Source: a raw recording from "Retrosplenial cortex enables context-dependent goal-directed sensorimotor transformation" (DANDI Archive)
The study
Thirsty head-fixed mice learn to lick for water within 1 s of a 3 ms deflection of one whisker, but only while one of two background noises plays (they alternate every 20 trials); licking after a 10 ms tone is always rewarded. The authors ask how context changes the flow of cortical activity from sensation to movement.

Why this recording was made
It is one of many from the task, not chosen for what it shows. Awake mouse PB188, left dorsal cortex through cleared skull, jRGECO1a (line inferred): brighter means more neuronal population calcium, though blood volume and movement also alter brightness. Single cells are not resolved. One dF/F panel, minus each pixel's 25th percentile in the clip, -2.9% (black) to +8.2% (white); no haemodynamic, motion or bleaching correction applied here. Anterior right, lateral up, midline along the bottom; top right corner is outside the brain. 200 frames, 0-29.85 s, 15 raw frames averaged in each (0.15 s). Brown noise: whisker not rewarded. Whisker deflections at 2.9 and 12.5 s, no-stimulus trial at 23.0 s; no lick response in any; other movements unlisted. Approximate atlas positions (x from left, y from top, %): whisker S1 (36,42), whisker S2 (34,26), tongue/jaw M1 (74,52), whisker M1/M2 (70,81), retrosplenial (43,90).

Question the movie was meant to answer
Does cortical fluorescence change around the whisker deflections, the no-stimulus trial or at other times, and if so where, when and for how long?

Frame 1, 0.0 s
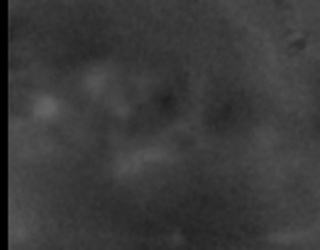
Excitatory and inhibitory neurons across the left dorsal cortex form a connected sensorimotor sheet, and jRGECO1a reports their pooled calcium, including that of dendrites and axons, rather than single-cell spikes. From other work, a whisker deflection travels through brainstem and thalamus to whisker S1, with whisker S2 responding almost together and whisker M1/M2 soon after; tongue/jaw M1 helps drive licking. Here brown noise means that a deflection earns no water, so the experiment probes whether the sensory response still arises and how far it spreads when no lick follows. At 0.15 s per frame, the order of areas within that fast relay will mostly be blurred together.

Nearly 3 s before the first deflection, the cortex is in a quiet but uneven state, with most areas close to their own low baseline. Small patches of modestly higher signal lie posterior to whisker S1, probably in visual or parietal association cortex, near the posterior S1/S2 region, and medial to whisker S1, probably in limb or trunk cortex. Cortex just anterior to whisker S1 and around lateral tongue/jaw M1 is slightly lower. This patchiness probably reflects spontaneous activity, though uncorrected blood volume could contribute, and one frame cannot separate them.

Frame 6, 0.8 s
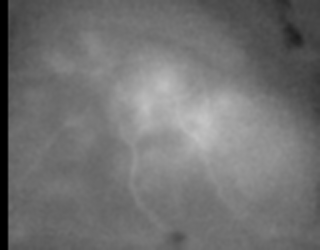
The dorsal cortex enters a spontaneous, widespread active state about 2 s before the first deflection, so the whisker stimulus cannot be driving it. At first, small patches around whisker S1 and in the probable limb/trunk cortex shift and strengthen. Between 0.3 and 0.5 s, jRGECO1a signal rises abruptly across the sheet, with a brief peak in posterolateral cortex, probably near auditory cortex. As that peak fades, cortex between orofacial S1 and tongue/jaw M1 becomes the most active at 0.6 s, and the zone from there back to anterior whisker S1 catches up by 0.8 s. Medial and posterior cortex rise less.

This pattern suggests a small face or body movement or a rise in arousal, with motor and sensory regions engaged almost together. Tissue outside the brain shifts slightly at 0.45 s, which supports a movement at the onset. The speed favours neuronal calcium over a slow blood-volume change. Vessels now stand out as bright lines, so a slower vascular change is added to the signal. The cortex that was lowest at the start is now among the most active.

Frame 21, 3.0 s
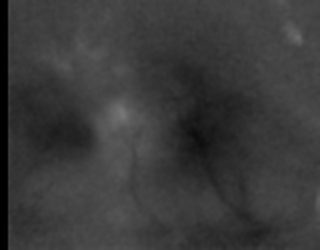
The spontaneous active state ends with one last orofacial burst, and a small, probably whisker-evoked response then appears in whisker S1 against a much quieter cortex. Activity stays high until about 2.0 s and is widest at 1.2 s, when medial cortex is also raised. By 2.2 s medial cortex has fallen, leaving foci in orofacial S1, the lateral edge of tongue/jaw M1 and posterior cortex. At 2.4 s the orofacial focus reaches the display ceiling while posterior cortex starts to drop, and it then fades through 2.9 s. A face movement or a local network burst could produce this.

By 3.0 s, just after the deflection, that focus has gone and whisker S1 holds a new compact rise of about 1.3% dF/F. The place and timing suggest thalamic input exciting the whisker map, and this mouse's rewarded deflections raise nearly the same spot one frame after the stimulus. Whisker S2 shows no separate rise. Whisker M1/M2 and tongue/jaw M1 fall instead, so no early motor spread is visible. In a delayed-lick task, orofacial cortex is briefly suppressed after a whisker deflection (PMC8285666), but here the fall began before the stimulus. Vessels and cortex around the former active zone are dark, probably partly from delayed blood-volume absorption.

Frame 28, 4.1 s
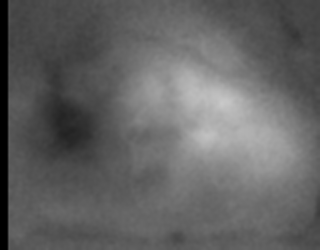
The brief sensory response gives way to two bouts of frontal activity, the second much larger. The whisker S1 focus weakens within 0.15 s and is gone by 3.3 s, as expected for a short thalamocortical volley followed by inhibition and calcium clearance. Meanwhile a focus appears at the lateral edge of tongue/jaw M1, near orofacial S1, with weaker activity anteriorly. A second focus joins just posterior to tongue/jaw M1 from about 3.5 s, and both almost vanish by 3.8 s. Tissue outside the brain shifts slightly at 3.3-3.5 s, so a small movement probably accompanied this first bout, perhaps triggered by the deflection.

By 3.9 s, the lateral frontal sheet reactivates abruptly, then spreads back into anterior S1 by 4.1 s, while whisker M1/M2 rises less. Recurrent corticocortical excitation probably recruits these linked areas. A lick is unlikely: none was recorded, and the flicker outside the brain that goes with this mouse's licks in rewarded trials is absent. The earlier spontaneous bout makes coincidence with the deflection plausible. Posterior cortex darkens, through suppression or blood volume.

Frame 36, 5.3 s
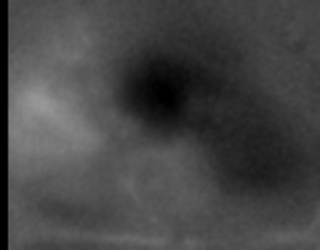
The cortex passes through a rapid sequence of regional activations, then sensorimotor cortex falls quiet. The frontal bout collapses at about 4.3 s, when a focus just medial to whisker S1 and posterior cortex are active instead. At 4.5 s probable orofacial S1 and lateral tongue/jaw M1 surge to the display ceiling, while probable limb/trunk cortex is low. By 4.7 s that band collapses; whisker S1 and posterior, probably visual or parietal, cortex are active, with a weaker patch at whisker M1/M2. Nearly 2 s after the deflection, this pairing suggests self-generated whisking or linked sensorimotor activity rather than a direct response. Orofacial and lateral motor cortex re-engage at 4.8 s while whisker S1 stays active.

By 5.3 s the signal from anterior whisker S1 into tongue/jaw M1 falls below baseline, while posterior cortex stays active. Such a fast, regional drop suggests synchronized neuronal silence plus calcium clearance, although blood volume or motion could deepen it. The large, slow membrane-potential swings of quiet wakefulness, which shrink during whisking (PMC10263341), are an alternative to movement for this alternation. Posterior cortex's quick recovery also makes slow blood volume a less likely sole cause of its earlier darkening.

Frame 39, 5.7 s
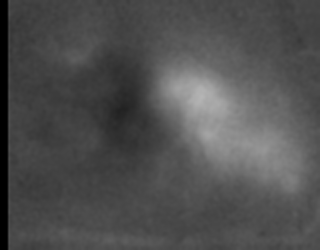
The sensorimotor cortex leaves its quiet state region by region, then orofacial S1 and tongue/jaw M1 become active together. Lateral frontal cortex recovers first: at 5.4 s a focus appears between orofacial S1 and tongue/jaw M1, with a weaker extension into M1, while anterior whisker S1 stays low. At 5.6 s that frontal signal is gone and probable orofacial S1 rises instead. By 5.7 s both form one active band reaching the anterior edge of tongue/jaw M1. Whisker S1 remains low, whisker M1/M2 rises little, and posterior activity fades.

This selectivity, nearly 3 s after the deflection, fits a spontaneous face or jaw movement or an orofacial network burst better than whisking or a delayed whisker response. Tissue outside the brain does not move, so any movement was small.

The separate recoveries show that the earlier low zone was not one unit. The frontal focus fades within 0.15 s, which neurons falling silent could produce: in Thy1-jRGECO1a mice the signal halves in about 0.11-0.18 s (PMC6181368).

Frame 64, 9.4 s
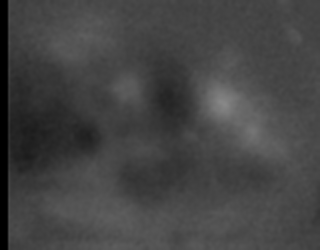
The orofacial-frontal network flickers on and off every few tenths of a second, and medial and posterior cortex then enter a deep low state, with no stimulus delivered. After a wide rise at 6.5-6.6 s, orofacial S1 stays active as frontal cortex weakens by 6.9 s and a posterior focus joins. Orofacial S1 and tongue/jaw M1 then surge near the display ceiling at 7.1 and 8.0 s, with near-baseline gaps at 7.2 and 7.7 s. At 7.5 s tongue/jaw M1, posterior and retrosplenial cortex are active together, suggesting arousal or a larger movement.

By 8.2 s orofacial S1 has fallen low while retrosplenial cortex remains raised. At 8.9 s probable limb/trunk, posterior and much of retrosplenial cortex drop to the display floor, while orofacial S1 is active. Limb and retrosplenial cortex partly recover by 9.2 s, when a strong focus fills the zone from anterior whisker S1 to orofacial S1, then sink again at 9.3 s and recover within one frame. Posterior cortex stays deeply low throughout and is still low at 9.4 s. Repeated fast recoveries beside active cortex argue for synchronized silence rather than blood volume alone, resembling the active-quiet alternation of quiet wakefulness.

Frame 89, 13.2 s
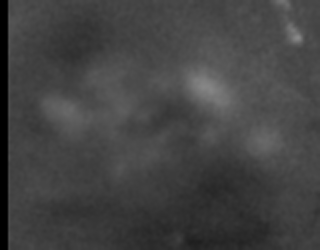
Activity rings the front of the whisker map for about a second, then collapses in the very frame of the second deflection and rebounds in orofacial rather than whisker cortex. At 10.1 s probable orofacial S1 is low together with limb/trunk cortex, while lateral frontal cortex stays weakly active. Orofacial S1 recovers by 10.7 s.

From 11.4 to 12.0 s a partial ring around anterior whisker S1 strengthens, with a weaker rise near whisker M1/M2, and at 12.2 s its orofacial side flares to near the display ceiling. This precedes the deflection, so self-generated whisking, facial feedback or a local burst is more likely than a stimulus response.

In the frame beginning 12.45 s, most of which follows the 12.5 s stimulus, orofacial S1 and tongue/jaw M1 drop sharply. Whisker input can suppress orofacial cortex in a delayed-lick task (PMC8285666), but equal drops recur here without stimuli. At 12.6 s orofacial S1 surges to the ceiling through tongue/jaw M1, while whisker S1 shows only a faint local rise, weaker than before the deflection. A small shift outside the brain follows at 12.8-12.9 s, so a movement may have been triggered, or coincided. By 13.2 s only weak lateral frontal and posterior foci remain, and medial frontal cortex is low.

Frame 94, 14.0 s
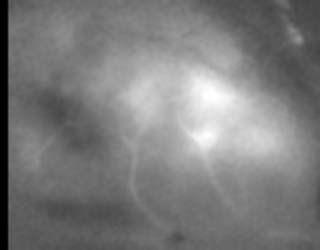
The lateral frontal network builds activity over about 0.3 s, then gives way to a sheet-wide active state that ends in a second, larger frontal and orofacial surge. From 13.2 to 13.5 s the focus at the lateral edge of tongue/jaw M1 strengthens, with weaker partners just posterior to M1 and at its anterior edge. The first two match the pair at 3.6 s, suggesting a recurring, linked motor-sensory circuit. Tissue outside the brain shifts at 13.5 s more than at any other time so far, so a small movement probably accompanied this focus, as at 3.3-3.5 s after the first deflection. By 13.7 s the foci fade while posterior, probably visual or parietal, cortex rises and stays active through 13.8 s.

At 14.0 s frontal foci merge across tongue/jaw M1, and cortex from anterior whisker S1 into orofacial S1 joins; whisker M1/M2 rises less. Posterior cortex drops sharply, repeating the opposition seen at 4.1 s.

This surge, 1.5 s after the deflection, is too late for the direct sensory relay. A face movement or a network burst is possible, but a lick is unlikely because tissue outside the brain is then still. Vessels sharpening from 13.7 s show a slow vascular contribution that cannot make the fast rise.

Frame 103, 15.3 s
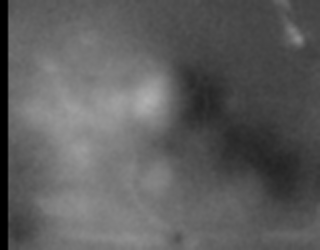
The frontal network fires again while whisker S1 stays active, and whisker S1 is left standing alone before frontal cortex falls silent. Tongue/jaw M1 fades by 14.3 s and only partly recovers, while cortex between whisker and orofacial S1 peaks at 14.1 s, perhaps from sensory feedback. Whisker S1 keeps rising and holds about 5% dF/F from 14.6 s. At 14.7 s the lateral edge of tongue/jaw M1 surges to the display ceiling together with posterior cortex, so frontal and posterior activity need not be opposed.

By 14.8 s both collapse and whisker S1, barely changed, stands out as a crescent; by 15.0 s it is a focus reaching toward S2, beside a weak frontal return. At 15.2 s a strong focus flares just anterior to it as posterior cortex dips again. At 2.1 to 2.7 s after the deflection, this sustained activity fits self-generated whisking better than an evoked response.

At 15.3 s M1 and its lateral edge drop below baseline while whisker S1 and its anterior zone stay active and posterior cortex returns. The order resembles 4.5 to 5.3 s, suggesting a recurring frontal-to-quiet sequence. Collapse within 0.15 s is steep but near what silent jRGECO1a neurons can show.

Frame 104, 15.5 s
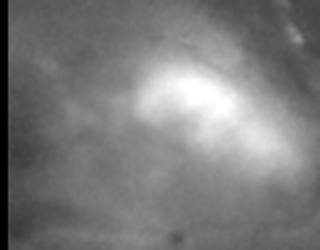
The orofacial sensorimotor network snaps from silence into one of the strongest surges so far. Within a single 0.15 s frame, probable orofacial S1 and the lateral edge of tongue/jaw M1 go from below baseline to the display ceiling, a jump of about 9% dF/F. Strong activity reaches anteriorly through tongue/jaw M1 and back to the anterior edge of whisker S1, which was already active. Core whisker S1 stays moderately active without rising, whisker M1/M2 and limb/trunk cortex rise only modestly, and part of posterior cortex fades.

Such a synchronized rise is plausible for jRGECO1a, which rises faster than it decays, and too fast for blood volume alone; little change outside the brain argues against a global artefact. In a tdTomato mouse, where calcium cannot contribute, orofacial signal never jumps by more than about 1.4% between frames. Recurrent excitation after brief silence could drive the surge, with or without a face or jaw movement, since the deflection was 3 s earlier. Recovery after 5.3 s was piecemeal, whereas here sensory and motor areas rejoin within one frame, so their order is unresolved.

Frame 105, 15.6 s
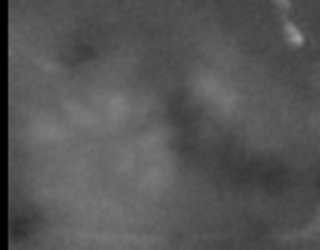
The orofacial and frontal network falls back to near-silence as abruptly as it fired, so the whole surge lasted no more than about 0.3 s. Probable orofacial S1 and the lateral edge of tongue/jaw M1 drop from the display ceiling to a faint residue. A band from just anterior to whisker S1 through tongue/jaw M1 falls to about baseline or slightly below. Whisker S1, probable limb/trunk and posterior cortex stay weakly above baseline and stand out mainly because frontal cortex fell further.

Feedback inhibition and synchronized loss of firing could end such a burst, perhaps as a brief face movement finished. The fall is steep but not beyond the sensor: in Thy1-jRGECO1a mice the signal halves in 0.11-0.18 s (PMC6181368), although virally expressed sensor is slower, about 0.39 s (PMC4846379). About a third of the peak, counted from the deepest low levels, remains after one frame, so much of this population must have stopped firing nearly at once. Tissue outside the brain barely changes, and the surface vessels do not flicker with the surge, so motion or blood volume probably added little.

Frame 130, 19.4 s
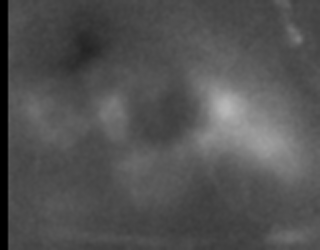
The orofacial and lateral frontal network alternates between bursts and lows, and its sensory and motor parts then separate. After a moderate return at 15.8 s, the band from orofacial S1 through lateral tongue/jaw M1 lies below baseline at 16.2 s, while posterior cortex and a strip from whisker S1 into probable limb cortex are active. By 16.5 s this reverses: orofacial S1 and tongue/jaw M1 surge, and posterior cortex then drops. At 17.0 s a compact focus at the posterior side of orofacial S1 reaches the display ceiling. At 17.4 s a focus in anterior whisker S1 adjoins a low patch in front of it.

Lateral frontal cortex is then active almost continuously from 17.7 to 18.8 s, peaking at 17.7 and 18.6 s, the second time with orofacial S1 at the ceiling. It is silent at 19.0 s and returns weakly by 19.4 s with whisker S1 but little orofacial S1. Frontal activity therefore does not require sensory partners at every moment, perhaps reflecting motor drive, arousal or intrinsic network bursts.

Nothing was delivered after 12.5 s, so these states are probably self-generated. Vessels outlined at 16.2 and 18.8 s show slower vascular changes on top.

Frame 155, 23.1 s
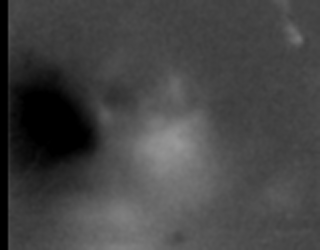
Without any stimulus, the cortex swings between posterior and frontal activity. At 20.0 s, posterolateral, probably auditory, cortex is active with small foci near orofacial S1 and just posterior to tongue/jaw M1. By 20.6 s, lateral frontal cortex lies at the display floor while posterior, probably visual, cortex is active. Posterior activity lasts about 1 s, to 21.5 s, interrupted in front by one brief orofacial and anterior frontal burst at 20.9 s. Retrosplenial cortex joins only for a moment at 21.3 s, suggesting a transient visual-retrosplenial link. By 21.9 s medial and posterior areas are low, and lateral tongue/jaw M1 is strongly active by 22.5 s before collapsing at 22.8 s.

In the frame beginning 22.95 s, as the no-stimulus trial starts, a strong focus flares in orofacial S1 and a shoulder of activity covers the whisker S1 spot that responded at 3.0 s, where the rise is larger than that response. At 23.1 s it is gone, probable limb/trunk cortex is active and posterior cortex stays deeply low. Spontaneous activity can therefore imitate a whisker response in place and timing, so the 3.0 s event is only probably evoked. Synchronized silence probably drives the low states.

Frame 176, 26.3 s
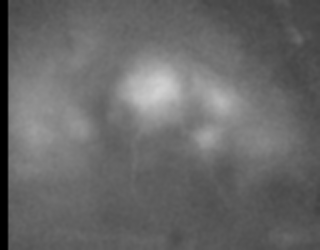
Whisker-related cortex and the orofacial-frontal network take turns, although no whisker stimulus was given. Posterior cortex recovers from its deep low by 23.7 s, as activity appears in posterior orofacial S1, and at 23.9-24.0 s lateral tongue/jaw M1 and posterior cortex are active together.

At 24.5-24.6 s a focus in the zone between whisker and orofacial S1 reaches the display ceiling. A band runs from it to whisker M1/M2, while lateral tongue/jaw M1 falls below baseline. This sensory-motor pairing suggests self-generated whisking or snout movement, though tissue outside the brain is still. The focus greatly exceeds the 3.0 s response but lies about 0.9 mm anterior and lateral to it, so it probably engages a different part of the face map.

The focus fades at 24.8 s, and tongue/jaw M1 with its lateral edge surges at 24.9-25.1 s. By 25.2 s the former focus is a partial ring with a low core, perhaps through local inhibition. Tongue/jaw M1 surges again at 25.7-25.8 s. By 26.3 s the sensory focus returns as the pair lateral and posterior to M1, seen at 3.6 and 13.5 s, strengthens again, which supports a recurring circuit.

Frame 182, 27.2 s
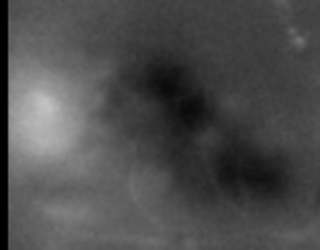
The cortex repeats a rapid orofacial-to-whisker-zone-to-quiet sequence while posterior, probably visual or parietal, cortex stays active. The sensory focus and its frontal partners fade by 26.7 s, and probable limb/trunk cortex falls to a low, with medial frontal cortex slightly low. At 26.9 s orofacial S1 through tongue/jaw M1 becomes active. By 27.0 s M1 has faded while a focus between whisker and orofacial S1 strengthens and limb/trunk cortex recovers. By 27.2 s a low band runs from orofacial S1 to cortex medial to tongue/jaw M1.

This order echoes 4.5 to 5.3 s but takes only about 0.3 s, long after any deflection. It fits a brief face movement, its sensory feedback, then synchronized silence, or an intrinsic burst crossing linked areas. The sensory focus goes from strong to below baseline within one frame, which demands almost complete silence even with fast jRGECO1a. Vessels outlined from 26.4 s show a slower vascular change on top.

Posterior activity has now lasted more than 1 s, far longer than the orofacial bursts, perhaps from a separate visual network.

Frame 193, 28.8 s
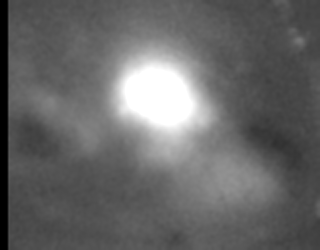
The cortex hands activity from lateral frontal to sensory areas through a run of growing sensory bursts, ending in the strongest sensory surge of this movie, with no whisker deflection delivered. Lateral tongue/jaw M1 and its lateral edge activate by 27.8 s while anterior whisker S1 and its border with orofacial S1 remain low; by 28.2 s this has reversed. The zone between whisker and orofacial S1 then pulses rather than climbing steadily: it is active at 28.2 s, weak at 28.4 s, strong at 28.5 s, weaker at 28.7 s and broadly at the display ceiling at 28.8 s. Whisker M1/M2 weakens and strengthens with the later pulses, and at 28.7 s the orofacial-frontal band sinks to the display floor before orofacial S1 joins the final surge within one frame.

Pulses about 0.3 s apart, near the limit of these frames, suggest repeated bursts in a linked whisker sensory-motor circuit. Self-generated whisking could drive them, but alternating bursts and silence also fit the synchronized activity of quiet wakefulness, and tissue outside the brain barely changes.

Posterior activity weakens slowly and is gone by 28.7 s, possibly a shift between visual and somatosensory engagement.

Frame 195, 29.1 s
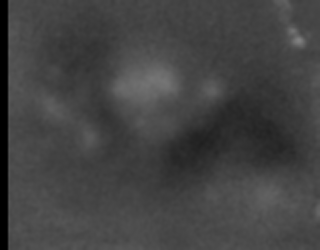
The sensory surge breaks up and passes activity forward to frontal cortex before the sensorimotor sheet falls quiet. At 28.9 s the focus leaves the display ceiling and splits into two weaker ones, one at the anterior lateral side of whisker S1 and one in orofacial S1. A moderate band now extends through previously low tongue/jaw M1 to anterior medial frontal cortex beyond whisker M1/M2. This suggests sensory cortex recruiting frontal areas through corticocortical projections, though frontal cortex had already begun to rise in the surge frame and a new movement could engage both.

By 29.1 s only weak residues remain in whisker S1, beside lateral tongue/jaw M1 and in medial frontal cortex. A band from probable limb cortex through tongue/jaw M1 falls below baseline, consistent with feedback inhibition and synchronized silence. Here quiet follows a sensory-to-frontal order, so the earlier motor-to-sensory sequence is not fixed. Most of the surge is gone within 0.3 s of its peak, a fall that fast transgenic jRGECO1a can follow if most of the population stops firing together.

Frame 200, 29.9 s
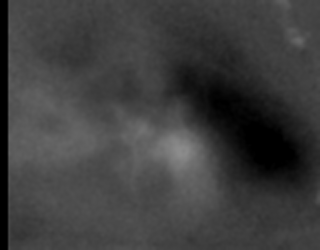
The sensorimotor sheet reactivates weakly from its quiet state, then ends the movie split in two, with probable limb/trunk cortex active beside a deeply low orofacial-frontal band. The whisker S1 residue fades by 29.4 s as cortex posterior to tongue/jaw M1 and medial frontal cortex rise slightly. At 29.6 s this is gone and anterior whisker S1 into orofacial S1 falls low. By 29.7 s a focus at the posterior side of orofacial S1 is active, with a weak band toward whisker M1/M2, recalling 24.6 s. Activity then centres near limb cortex by 29.9 s, while orofacial S1 through tongue/jaw M1 drops toward the display floor. The drop is consistent with synchronized silence, and no shift outside the brain marks it.

Posterior cortex, near baseline since the surge, rises only slightly at the end. Overall, spontaneous swings dwarf the small 3.0 s whisker response, and the 12.5 s deflection gave no separable one; averaging across trials would be needed.

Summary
Thalamic input and recurrent corticocortical excitation can engage linked sensory and motor areas, which jRGECO1a reports as pooled calcium. Here the cortex alternated between regional bursts and quiet, mostly independently of the task events. A sheet-wide active state arose at 0.3-0.5 s, before any deflection. A small whisker S1 rise appeared at 3.0 s and faded by 3.3 s. Orofacial S1 and tongue/jaw M1 then surged repeatedly (3.9-4.5, 7.1, 8.0, 12.6, 14.7, 15.5, 18.6 and 25.7 s). Between surges this band often fell low (5.3, 12.5, 15.3, 20.6, 28.7, 29.9 s), while posterior cortex could stay active. Posterior cortex had its own deep lows (8.9, 22.1, 23.1 s). The zone between whisker and orofacial S1 surged with whisker M1/M2 at 24.5 and 28.8 s. The bursts may accompany small face movements, but none looked like this mouse's licking, and large slow fluctuations are also typical of quiet wakefulness (PMC10263341). The fast collapses fit synchronized silence, because transgenic jRGECO1a can halve in 0.11-0.18 s (PMC6181368); a tdTomato mouse shows slow vascular and movement signals but no comparable regional flicker.

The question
Partly. Cortical fluorescence clearly changes throughout, with orofacial bursts usually lasting 0.15-0.45 s and posterior bouts 1 s or more, but its link to the deflections is weak. After the first deflection, a compact whisker S1 rise of about 1.3% at 3.0 s lasted under about 0.4 s, with no clear S2 or early motor spread. This mouse's rewarded deflections raise nearly the same spot with the same delay, so the rise is probably evoked. Around the second, orofacial S1 and tongue/jaw M1 fell at 12.45 s and surged at 12.6 s, while whisker S1 showed no clear separate response. Small shifts outside the brain followed both deflections (3.3-3.5, 12.8-12.9 and 13.5 s), so slight movements may have been triggered. As the no-stimulus trial began, activity at 22.95 s covered the same whisker S1 spot more strongly than at 3.0 s, so chance events can imitate a response. Similar or larger swings occurred away from trials (5.7, 15.5, 24.5, 28.8 s). Two deflections cannot establish an evoked response or a context effect.

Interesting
1. A focus at the lateral edge of tongue/jaw M1 repeatedly pairs with one just posterior to M1 (3.6, 13.5, 18.0, 26.3 s). They could be linked motor and sensory nodes for one facial movement; small shifts outside the brain accompany the first two. The posterior spot sometimes lights alone (14.4 s) and lies near a vessel. Moderate confidence in the recurrence, low in its function. Test with jaw and tongue video, atlas registration and local optogenetic silencing.

2. Orofacial S1 and tongue/jaw M1 often rise or fall as one oblique band (5.7, 15.3, 29.9 s), sometimes reversing within 0.15 s, far faster than in this mouse's rewarded, licking recording. This could be the synchronized bursts and silences of a quiet, unengaged cortex. High confidence in the coupling, moderate in a neuronal cause, low in the behavioural state. Test with electrodes in both areas, full-rate imaging, and pupil and face video.

3. Without a deflection, the zone between whisker and orofacial S1 surges with whisker M1/M2 (24.5, 28.8 s), well beyond the 3.0 s response and about 0.9 mm from it; the second surge comes in pulses about 0.3 s apart. Active whisking, snout movement or an intrinsic rhythm could drive it. Moderate confidence in the pairing, low in the cause. Test with whisker tracking, comparing surges before and after whisker trimming or facial-nerve block.

